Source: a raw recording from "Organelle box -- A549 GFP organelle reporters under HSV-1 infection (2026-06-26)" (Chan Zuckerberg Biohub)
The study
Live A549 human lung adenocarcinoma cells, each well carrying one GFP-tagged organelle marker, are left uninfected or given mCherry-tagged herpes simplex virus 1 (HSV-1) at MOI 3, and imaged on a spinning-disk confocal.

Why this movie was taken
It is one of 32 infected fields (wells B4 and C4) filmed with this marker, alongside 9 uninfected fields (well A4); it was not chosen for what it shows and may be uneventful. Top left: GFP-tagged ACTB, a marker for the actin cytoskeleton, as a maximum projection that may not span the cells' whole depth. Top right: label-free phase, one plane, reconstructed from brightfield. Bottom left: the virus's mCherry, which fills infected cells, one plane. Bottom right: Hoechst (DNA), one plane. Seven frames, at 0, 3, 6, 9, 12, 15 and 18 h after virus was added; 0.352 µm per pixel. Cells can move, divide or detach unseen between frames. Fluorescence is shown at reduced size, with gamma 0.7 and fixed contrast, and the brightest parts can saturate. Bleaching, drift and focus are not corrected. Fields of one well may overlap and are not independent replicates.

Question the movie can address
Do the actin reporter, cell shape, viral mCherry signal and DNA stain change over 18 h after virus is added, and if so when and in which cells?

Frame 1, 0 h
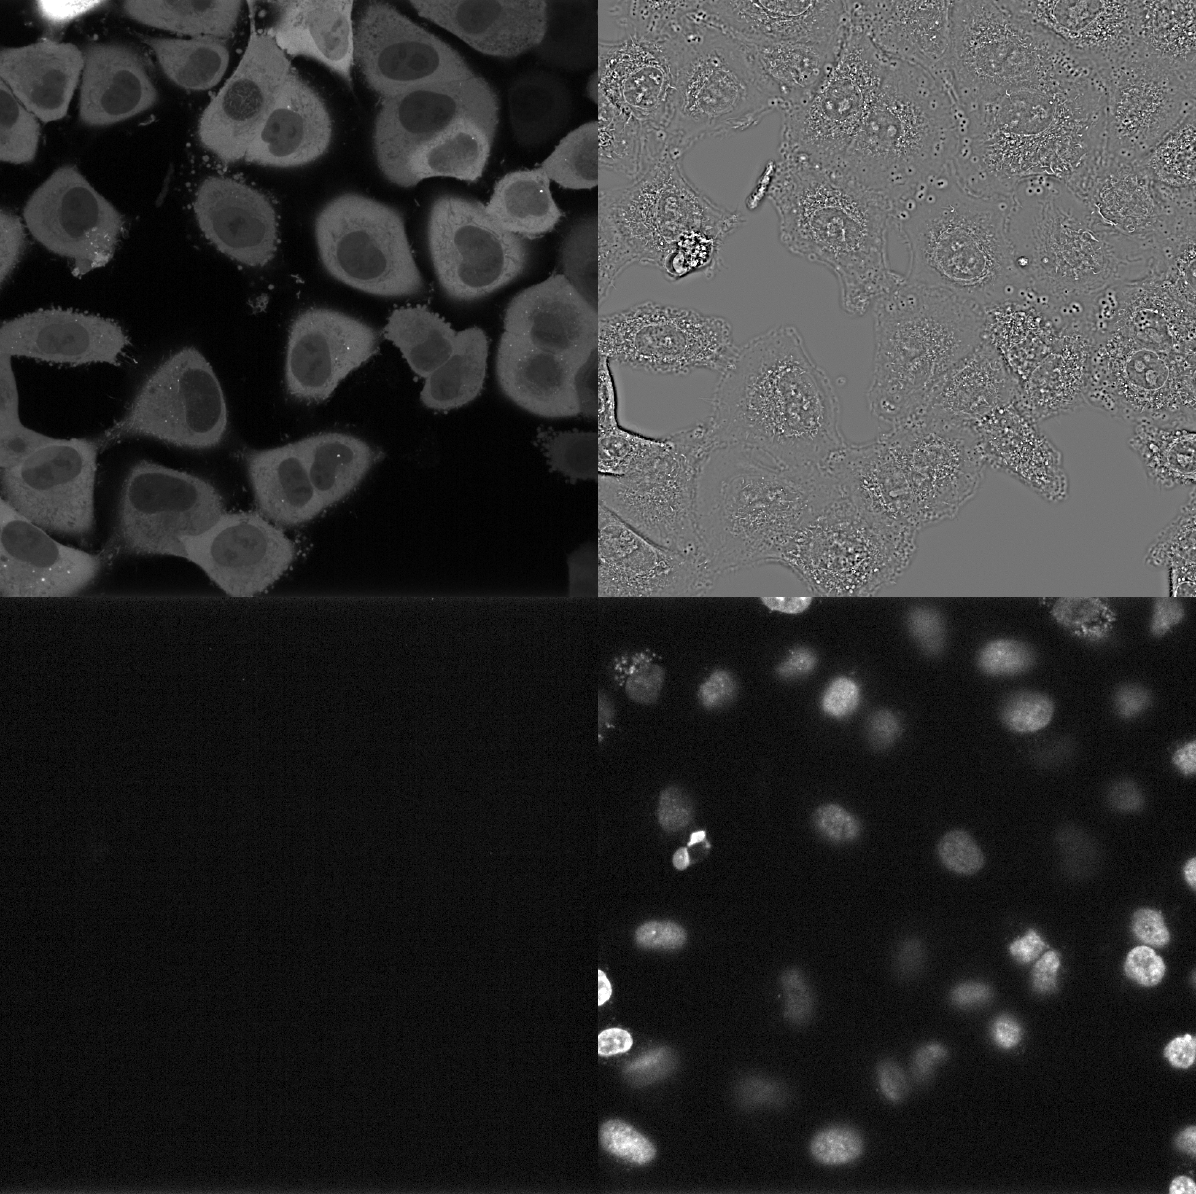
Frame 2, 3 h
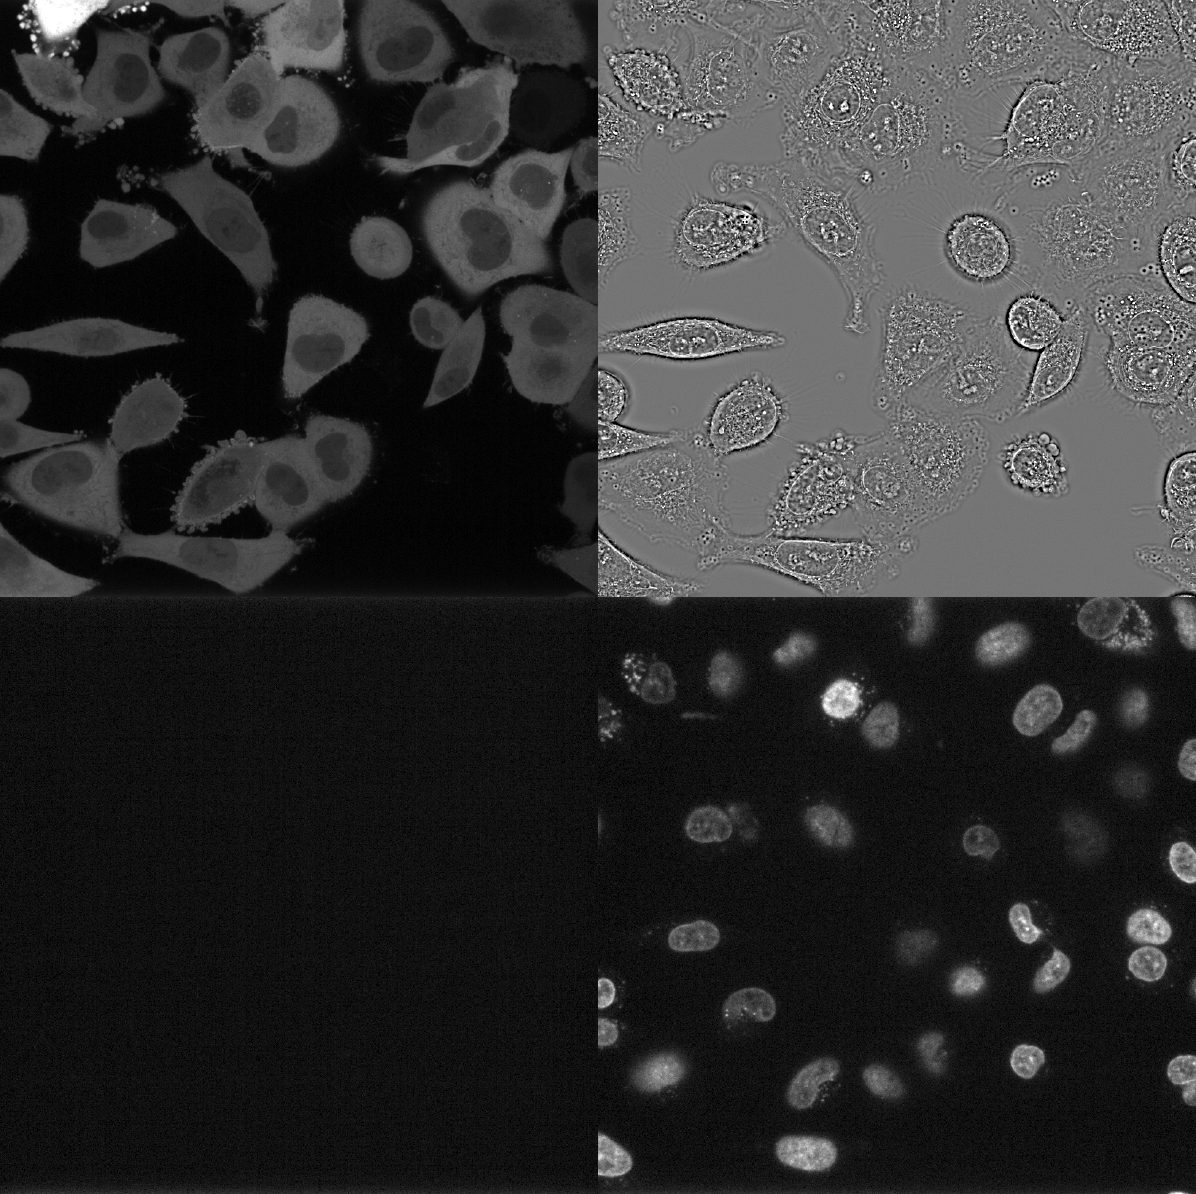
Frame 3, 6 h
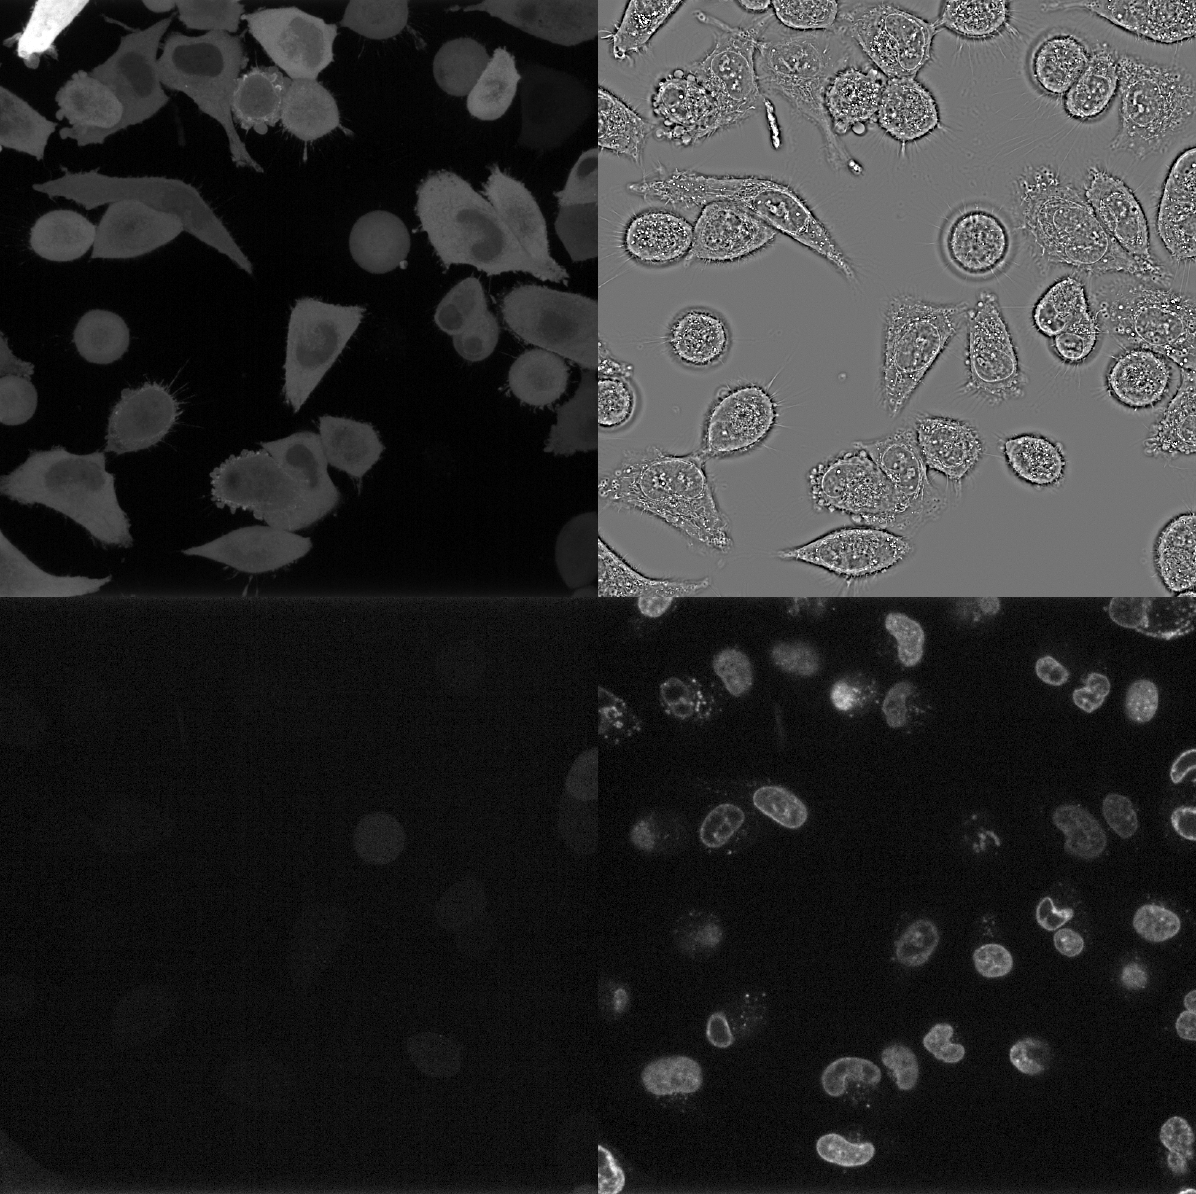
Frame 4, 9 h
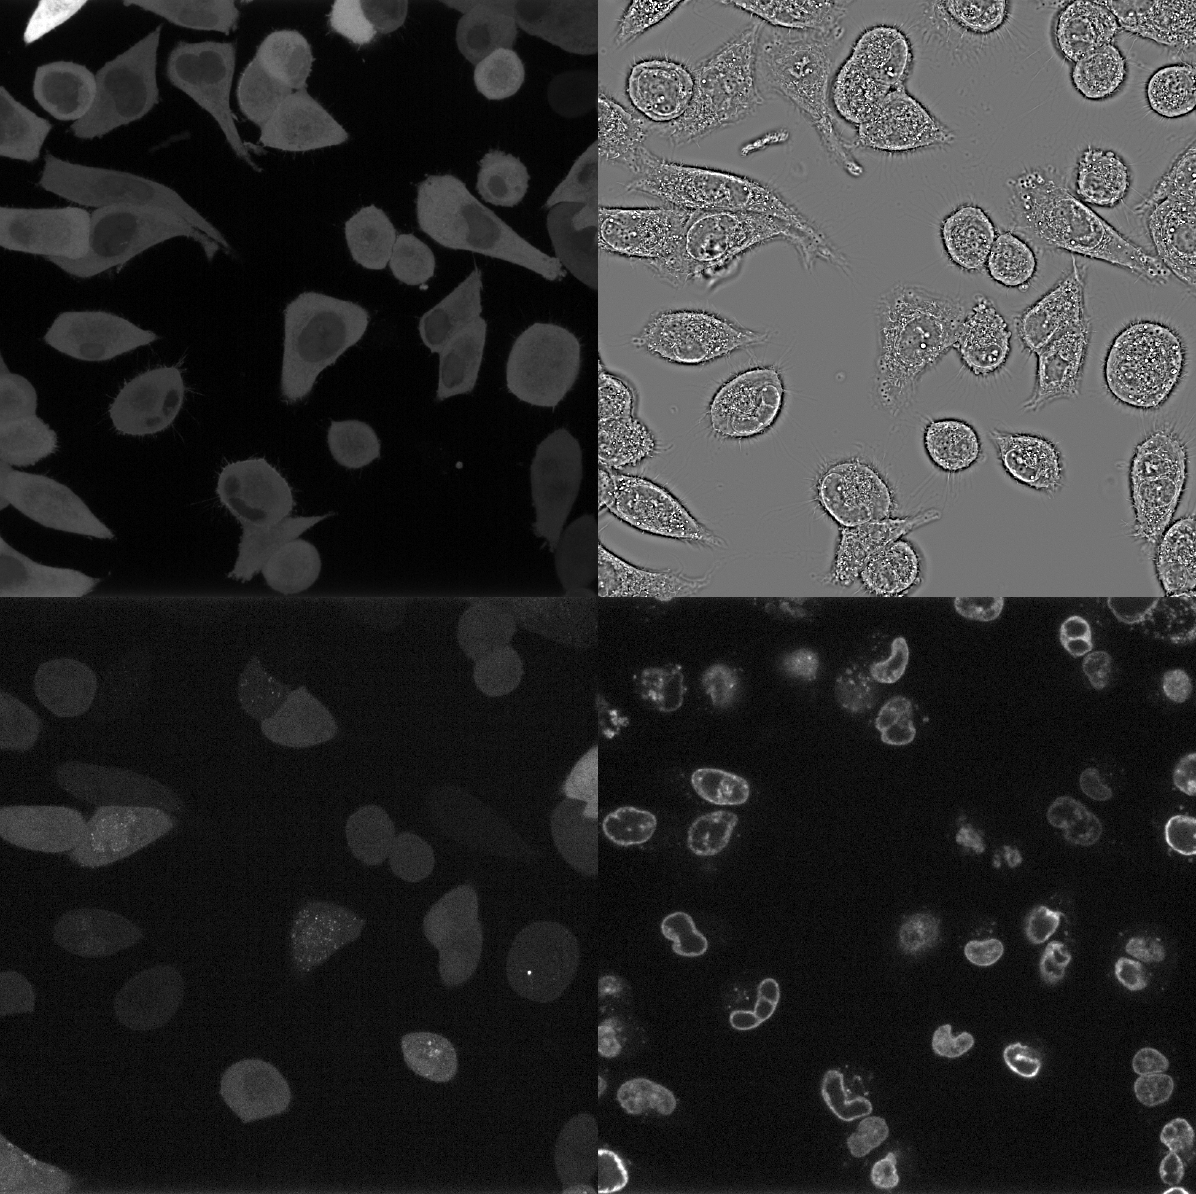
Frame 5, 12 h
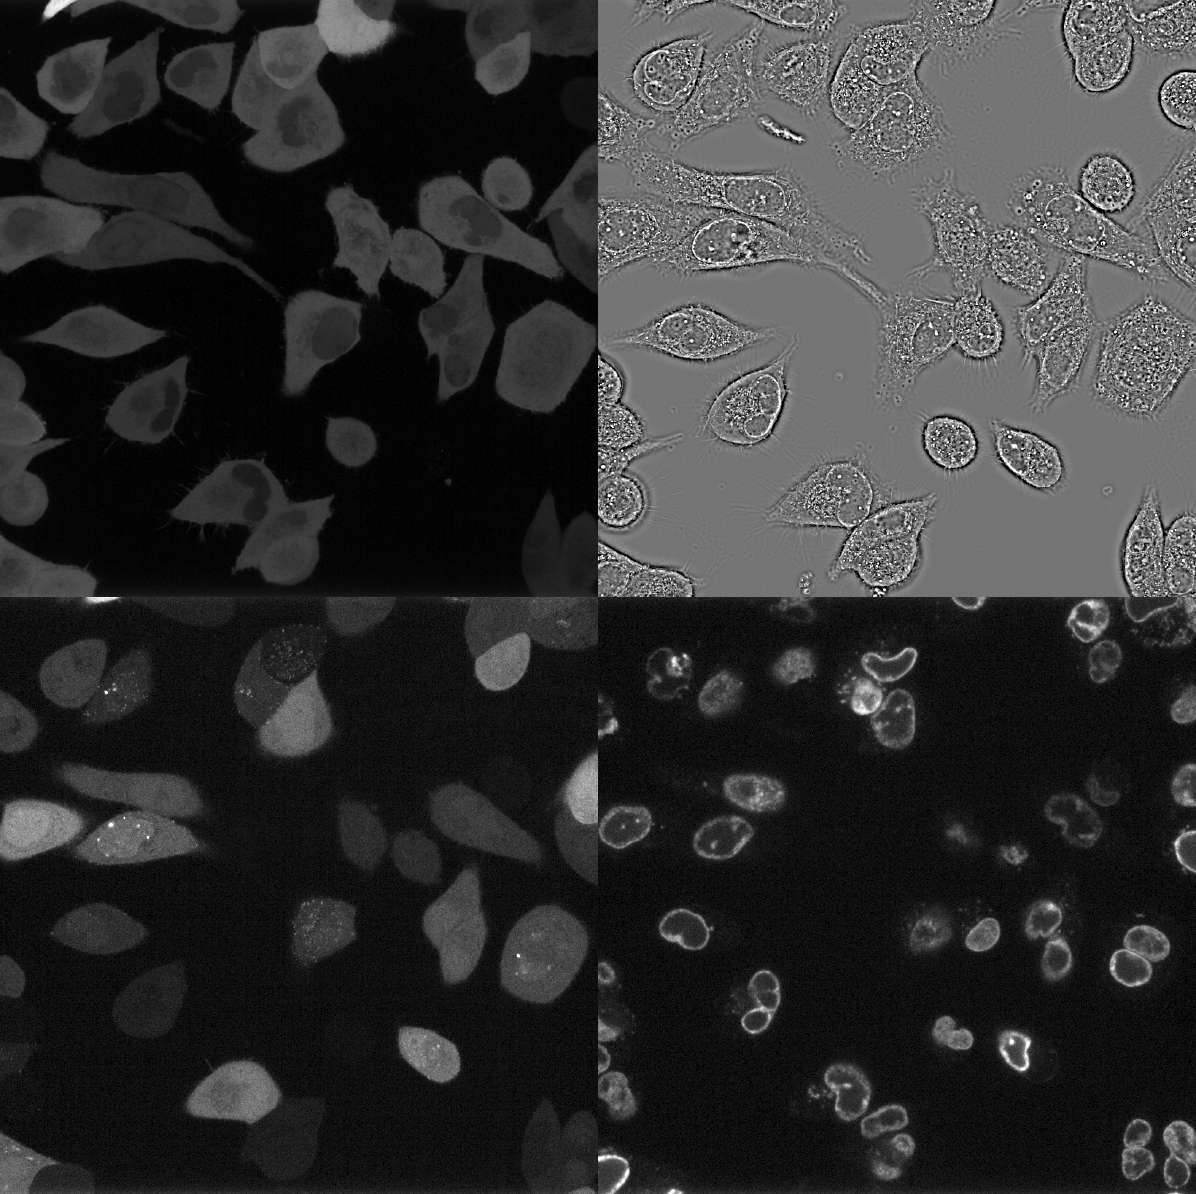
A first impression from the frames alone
Contraction is biphasic: it peaks before strong viral expression and partly reverses while expression rises. Seen: cells lose spread area by 3 h, with no detectable mCherry, are most rounded at about 6 to 9 h, then respread from 9 to 15 h while mCherry increases and nuclei become hollow. Uninfected fields kept spreading. Known: HSV-1 infection is usually described as progressing toward rounding. Inference: the first wave may come from virus entry, incoming tegument proteins, immediate-early proteins or something in the inoculum, and cells recover from it independently of later viral load. All uninfected fields are from one well, so a handling difference is not excluded.

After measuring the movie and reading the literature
Infected cells round up early; some spread again
Lung cells given herpes simplex virus pulled in and rounded up within 3 to 9 hours in all four fields examined; 7 of 8 hand-picked rounded cells later spread out again while their viral signal rose, but whole fields regained only about 4 to 35% of the lost area.

The tests that would settle the cause cannot be run on these movies: virus-free inoculum, inactivated virus and entry-blocked virus are absent, and there is one uninfected well. What follows is what can be seen.

A549 cells given HSV-1 contract early. In the main field the area covered by the actin reporter falls from 0.60 of the frame at 0 h to 0.53 at 3 h, 0.40 at 6 h and 0.38 at 9 h, without loss of nuclei. mCherry is undetectable at 3 h and faint at 6 h. All 4 infected fields contract and neither of 2 uninfected fields does; two of the infected fields share about 70% of their area. Projection did not create this, since single-plane phase agrees.

Some cells then re-spread. I followed 8 cells that were compact at 6 or 9 h, in two wells; 7 re-spread by 18 h and one merely elongated. Three of them go from elongated to a smooth ball and back, near the same place. These cells were chosen for being compact and trackable, so 7 of 8 is not a population rate. Over 22 tracked cells, 9 grew by more than 15% between 9 and 15 h, 3 shrank and 10 changed little. Fields regain little: by 15 h about 21-35% of the loss in the main field, 11-21% in B4_4, 11-23% in C4_4 and 4-12% in C4_11, across GFP and phase. The part of B4_4 not shared with the main movie regains 6%. 'Early contraction with partial recovery in some cells' fits; a general biphasic response does not. The claim that larger clusters are spared was not upheld.

The interpretation is undecided. Contraction before mCherry fits virion proteins or immediate-early genes, but the reporter's promoter is unstated and mCherry matures slowly. A passing inoculum effect also fits. Independence from viral load is not shown: area change against mCherry has opposite signs in two fields, neither significant, and the automated test is inconsistent. mCherry rose in all 7 re-spreading cells during re-spreading, but also in the one that barely re-spread.

The nearest paper opened ties HSV-1 rounding to late expression in fibroblasts (PMC7948757). Contraction and recovery is reported for vaccinia, in a study that did not sample HSV-1 between 0 and 8 h (PMC6249643). What is left as new is the early, partly reversible rounding in A549 cells, a new case of a known kind.

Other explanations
1. Inoculum, medium or handling effect that wears off. For: dip before mCherry, then partial recovery; one uninfected well; no mock treatment described. Against: contraction deepens through 6-9 h and most area is still missing at 18 h in 4 of 4 fields. As main cause about 0.25; untestable here.
2. Projection, averaging or selection artefact. The GFP maximum projection may miss depth, but single-plane phase shows contraction in 4 of 4 and partial recovery, and close-ups show it cell by cell. Averaging over a field does hide mixed behaviour, and hand-picking compact cells inflates 7 of 8: a cell chosen when smallest can mostly only grow. About 0.05 for contraction; the recovery's size is affected.
3. Mitotic rounding, then daughters spreading. For: a round main-field cell at 3-6 h is replaced by two small cells at 9 h. Against: close-up cells A, c and d return as single cells near their old shape and position. A few cells only, about 0.05 overall.
4. Cell entry into the field or mistaken identity between 3 h frames. Nuclei do not rise after 9 h (47, 46, 44, 47), but identity is inferred from position; D is uncertain because two cells adjoin at 3 h. About 0.1 for the recovery.
5. Late flattening or fusion rather than recovery. For: D becomes very large (1,027 um2 at 12 h) and shows two nuclei late. Against: A, c, d re-spread without it. About 0.15, for some cells.

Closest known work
Nearest: PMC7948757 (passages opened): HSV-1 with ICP0 and gC reporters in HFF cells, live at 3.5-9.5 h; cells start to round when gC appears and stay rounded late. Same: HSV-1 rounding timed against viral reporters. Differs: rounding with late expression; no re-spreading in the passages read.
PMC6249643 (passages opened): label-free live imaging; vaccinia-infected HeLa cells shrink by about 50% and recover within 0-8 h; HSV-1 reported without volume oscillations, CPE from 8-10 h. Same: contraction then recovery in infection, by another virus. Differs: volume, HeLa, MOI 10; HSV-1 sampled at 0 and 8-16 h, so an early dip could be missed.
PMC13431605 (passages opened): US3-dependent biphasic F-actin in HSV-1 infected N2A cells, up at 6 h, down at 12-24 h. Differs: F-actin amount, not spread area.
PMC5850386 and PMC10385634, passages opened: early Rho GTPase and Rap1b signalling; mechanism leads only. PMC8310316, passages opened: HSV-1 plaques, no early contraction in passages read.
Left as new: pre-mCherry contraction with later re-spreading of individual A549 cells under HSV-1. Transient rounding in cytomegalovirus is recalled, not tested (a check returned nothing on it).

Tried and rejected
Isolated-blob area and circularity: 0-7 objects per frame, too few. Automated watershed against mCherry: nominally significant correlations change sign; confluent controls under-segmented, so their per-cell areas are not used. Impression that cells still round at 9 h are mCherry-poor: not upheld by that automated test. Cluster protection: tested by tiles and by object size, not upheld; component retention is crude because cells move. First phase mask was loose and spiked at 12 h in B4_6; at the lower new threshold that spike persists (0.679), so the higher threshold is quoted for the curve. Registration locked onto tiny overlaps for non-overlapping pairs and was not used for drift. B4_4 dropped as an independent replicate.

